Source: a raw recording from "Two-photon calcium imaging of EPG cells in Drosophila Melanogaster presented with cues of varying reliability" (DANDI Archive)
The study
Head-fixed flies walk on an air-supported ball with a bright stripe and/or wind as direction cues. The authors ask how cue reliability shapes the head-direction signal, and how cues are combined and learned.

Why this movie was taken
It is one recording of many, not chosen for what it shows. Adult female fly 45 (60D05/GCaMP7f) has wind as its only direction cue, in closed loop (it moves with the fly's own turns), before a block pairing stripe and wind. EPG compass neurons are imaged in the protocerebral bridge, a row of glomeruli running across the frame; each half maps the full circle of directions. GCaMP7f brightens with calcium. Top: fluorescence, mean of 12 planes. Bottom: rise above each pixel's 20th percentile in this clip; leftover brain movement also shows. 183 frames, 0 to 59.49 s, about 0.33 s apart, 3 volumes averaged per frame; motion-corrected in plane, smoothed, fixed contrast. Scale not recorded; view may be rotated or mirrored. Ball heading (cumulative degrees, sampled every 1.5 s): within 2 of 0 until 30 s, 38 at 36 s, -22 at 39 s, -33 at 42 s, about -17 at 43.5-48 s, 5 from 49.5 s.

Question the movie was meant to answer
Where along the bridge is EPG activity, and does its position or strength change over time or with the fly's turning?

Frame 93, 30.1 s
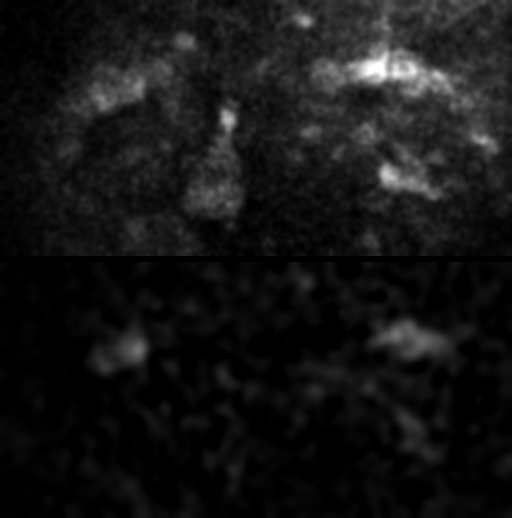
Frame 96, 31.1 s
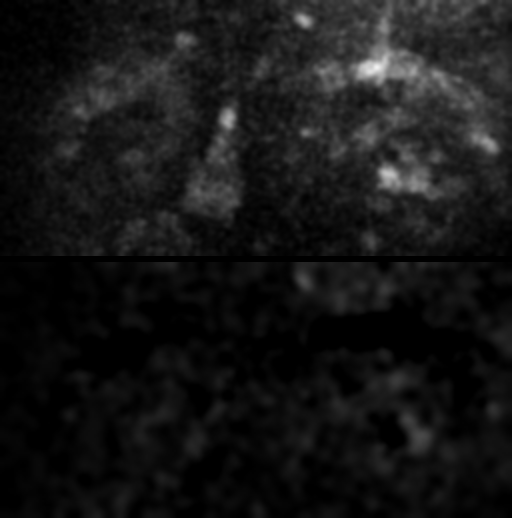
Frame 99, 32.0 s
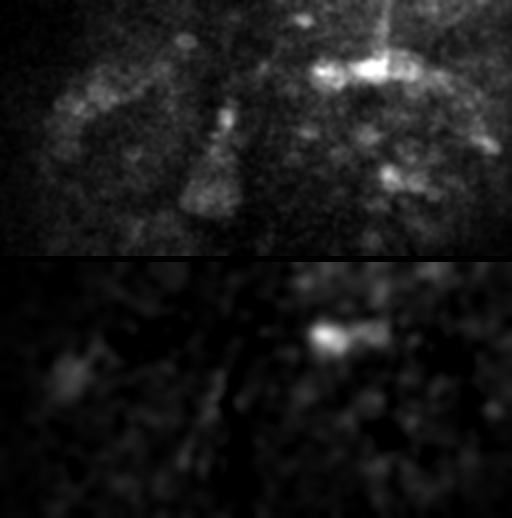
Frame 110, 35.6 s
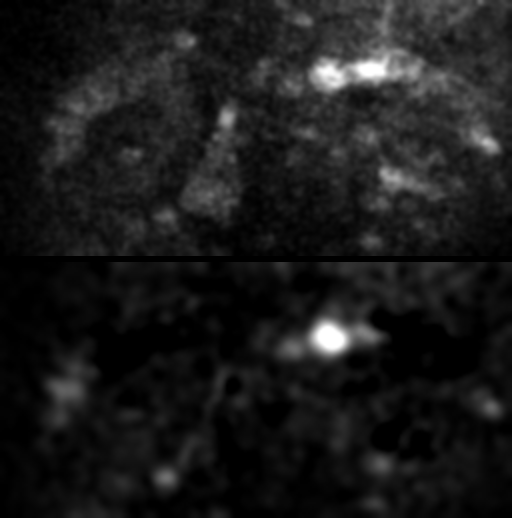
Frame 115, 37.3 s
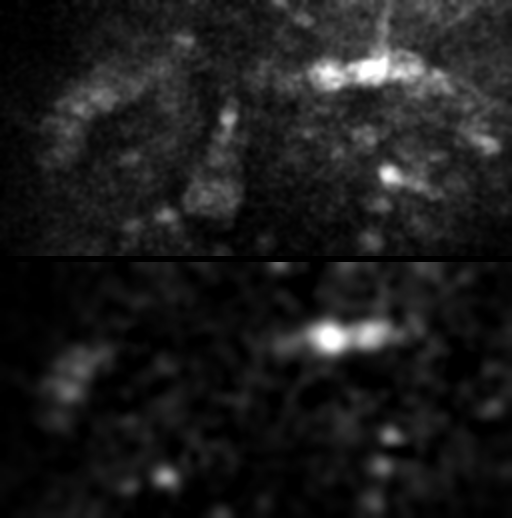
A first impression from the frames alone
The compass falls silent as turning begins and restarts its bump two to three glomeruli away. Seen: both bumps vanish by 30.7-31.1 s, even the bright baseline glomeruli dim, and by 32.0 s matched bumps appear in new places. Ball heading is only 6 degrees at 31.5 s and 13 at 33 s, so integrating that turn should move the bump far less than a jump of two to three glomeruli (roughly 90-135 degrees if one glomerulus is about 45). Earlier losses at about 5-6, 11.1, 16.7 and 24.5 s each ended in the old place. Established: ring attractor models allow a bump to move by continuous shifting or by dying and re-forming. Inference: this looks like a reset through near silence at the switch from still to turning. The deep loss may have erased the stored position, or a cue or state signal may have reseeded it. One event, with possible depth movement during the collapse.

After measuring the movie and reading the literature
Fly compass dims, then relights elsewhere
Once in one fly, the brain's direction signal sat in one place for 30 seconds of near-stillness, sank to baseline for about one second as the fly began to turn, and came back two to three compass segments away although the ball heading had changed by only 5 to 12 degrees.

EPG neurons carry a bump of activity that stands for heading, repeated in each half of the bridge. For 30 s this fly barely turned and a weak bump stayed put. At 30.4-31.7 s it faded to baseline and re-formed elsewhere. This is one event, in one of six movies; the other five do not repeat it.

What is missing comes first. Full-rate volumes, ball and wind traces and a reference fluorophore were not available, so cause and mechanism are untested.

The event itself is real. Both halves fell below every earlier dip and recovered by frame 99, although the dim half is as low again in the late fade. Normalising each frame to its own mean still removes the old bump, so uniform dimming is not the answer. The new bump appears 2-2.7 glomeruli away in both halves, while heading changes by 5-12 deg. The largest step in 22 still-period comparisons is a quarter of the event's. When the fly stands again at heading 5, the bump remains at 0.8-1.4 rather than returning to 3.8: the offset has changed from 172 to 53 deg, assuming 45 deg per glomerulus.

Could processing have made it? The picture is a mean of 12 planes and of three volumes, from a 60 s excerpt. Averaging volumes can blur or hide a slide shorter than a frame or two, and averaging planes can mix a depth change into brightness. Nearby tissue did brighten by 10-15% at that moment. Neither readily yields a lasting, matched move in both halves. The excerpt cannot show how often this happens, and the clip was picked as the most turning of three random stretches.

Whether the gap was a true blackout is less certain. A simulated slide at the still bump's strength would have stayed visible in every gap frame, and nothing was seen at frames 96-97. Yet just before, at frames 94-95, intermediate glomeruli in the bright half rose beyond their still range. A slide that began and then dimmed remains open.

Other flies limit the claim. Fly 34 brightened again in the same place; fly 33 relocated twice with both places lit together. Relocation does not require silence, and restarting does not require relocation.

No passage found in the source paper reports this; I read it partly by keyword. The nearest opened paper links low population activity to a labile heading signal in mice (PMC10060160). The key fly paper on standing bumps could not be opened. I commit to loss and re-formation of a weak bump with a new offset (60%); a true reset through silence gets 22%.

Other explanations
1. A slide at reduced amplitude, or a slide that began and then faded. FOR: lean toward the new place in both halves at frames 94-95, beyond the still range in the bright half. AGAINST: intermediate glomeruli at or below baseline at frames 96-98; the simulated slide at still amplitude should have been visible. Not excluded at low amplitude. About 25%.
2. A brief unsampled turn or wind rotation near 31 s. FOR: heading every 1.5 s, no nozzle trace. AGAINST: samples of 1, 6, 13 need an out-and-back turn, and the offset change lasts. About 10%; untestable here.
3. Axial movement. FOR: nearby tissue brightened 10-15% with the dip. AGAINST: that brightening lasts ~20 s while the bridge recovers at frame 99; the bump contrast itself vanished; both halves moved together; the trunk was unchanged. May deepen the dip; as the cause of relocation about 5%.
4. Ordinary jump of a poorly anchored bump, with the dip incidental. Fly 33 relocates twice without silence. This overlaps the leading account and differs only in giving the silence no role.

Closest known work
Nearest opened: PMC10060160 (Ajabi 2023, opened by passages). Same: in the head-direction population, low network gain goes with drift and a labile position, and gain relates to reset speed. Differs: mouse, cue removal and return; not a one-second dip at movement onset. Left as new: one fly EPG example of dip plus relocation at the end of standing.
PMC5440168 (Turner-Evans 2017, opened by passages): E-PG bump drifts in darkness, shows large slow shifts, and cue jumps can reset it; no silent re-formation found.
PMC9729112 (Fisher 2022, opened by passages): bump amplitude rises with rotational speed and dopamine neurons respond to turning; no single-event reset found.
PMC12321575 (source, opened by passages): offsets and remapping, no silent restart found.
PMC10881393 (opened by passages): excludes standing times; nothing matching.
PMC4704792 (Seelig and Jayaraman 2015): not openable. From memory it describes bump persistence and fading in standing flies, so the true nearest result may be there. Kim et al. 2017 known by citation only.

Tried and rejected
In-plane motion and saturation. Uniform dimming of the bridge as the whole explanation: rejected, because within-frame contrast vanished. Full-amplitude slide: disfavoured by simulation. Position noise: largest still step 0.58 against 2.25. My first statement that the fade-time lean lies within the still range: withdrawn for the bright half, whose intermediate glomeruli exceed it; the centroid and two-half ratio tests stayed within range. 'Earlier deep losses' as equal controls: rejected, they are shallower. The 42 s dip as a second silent reset: rejected, the halves disagree. A constant heading gain after the event: not established.

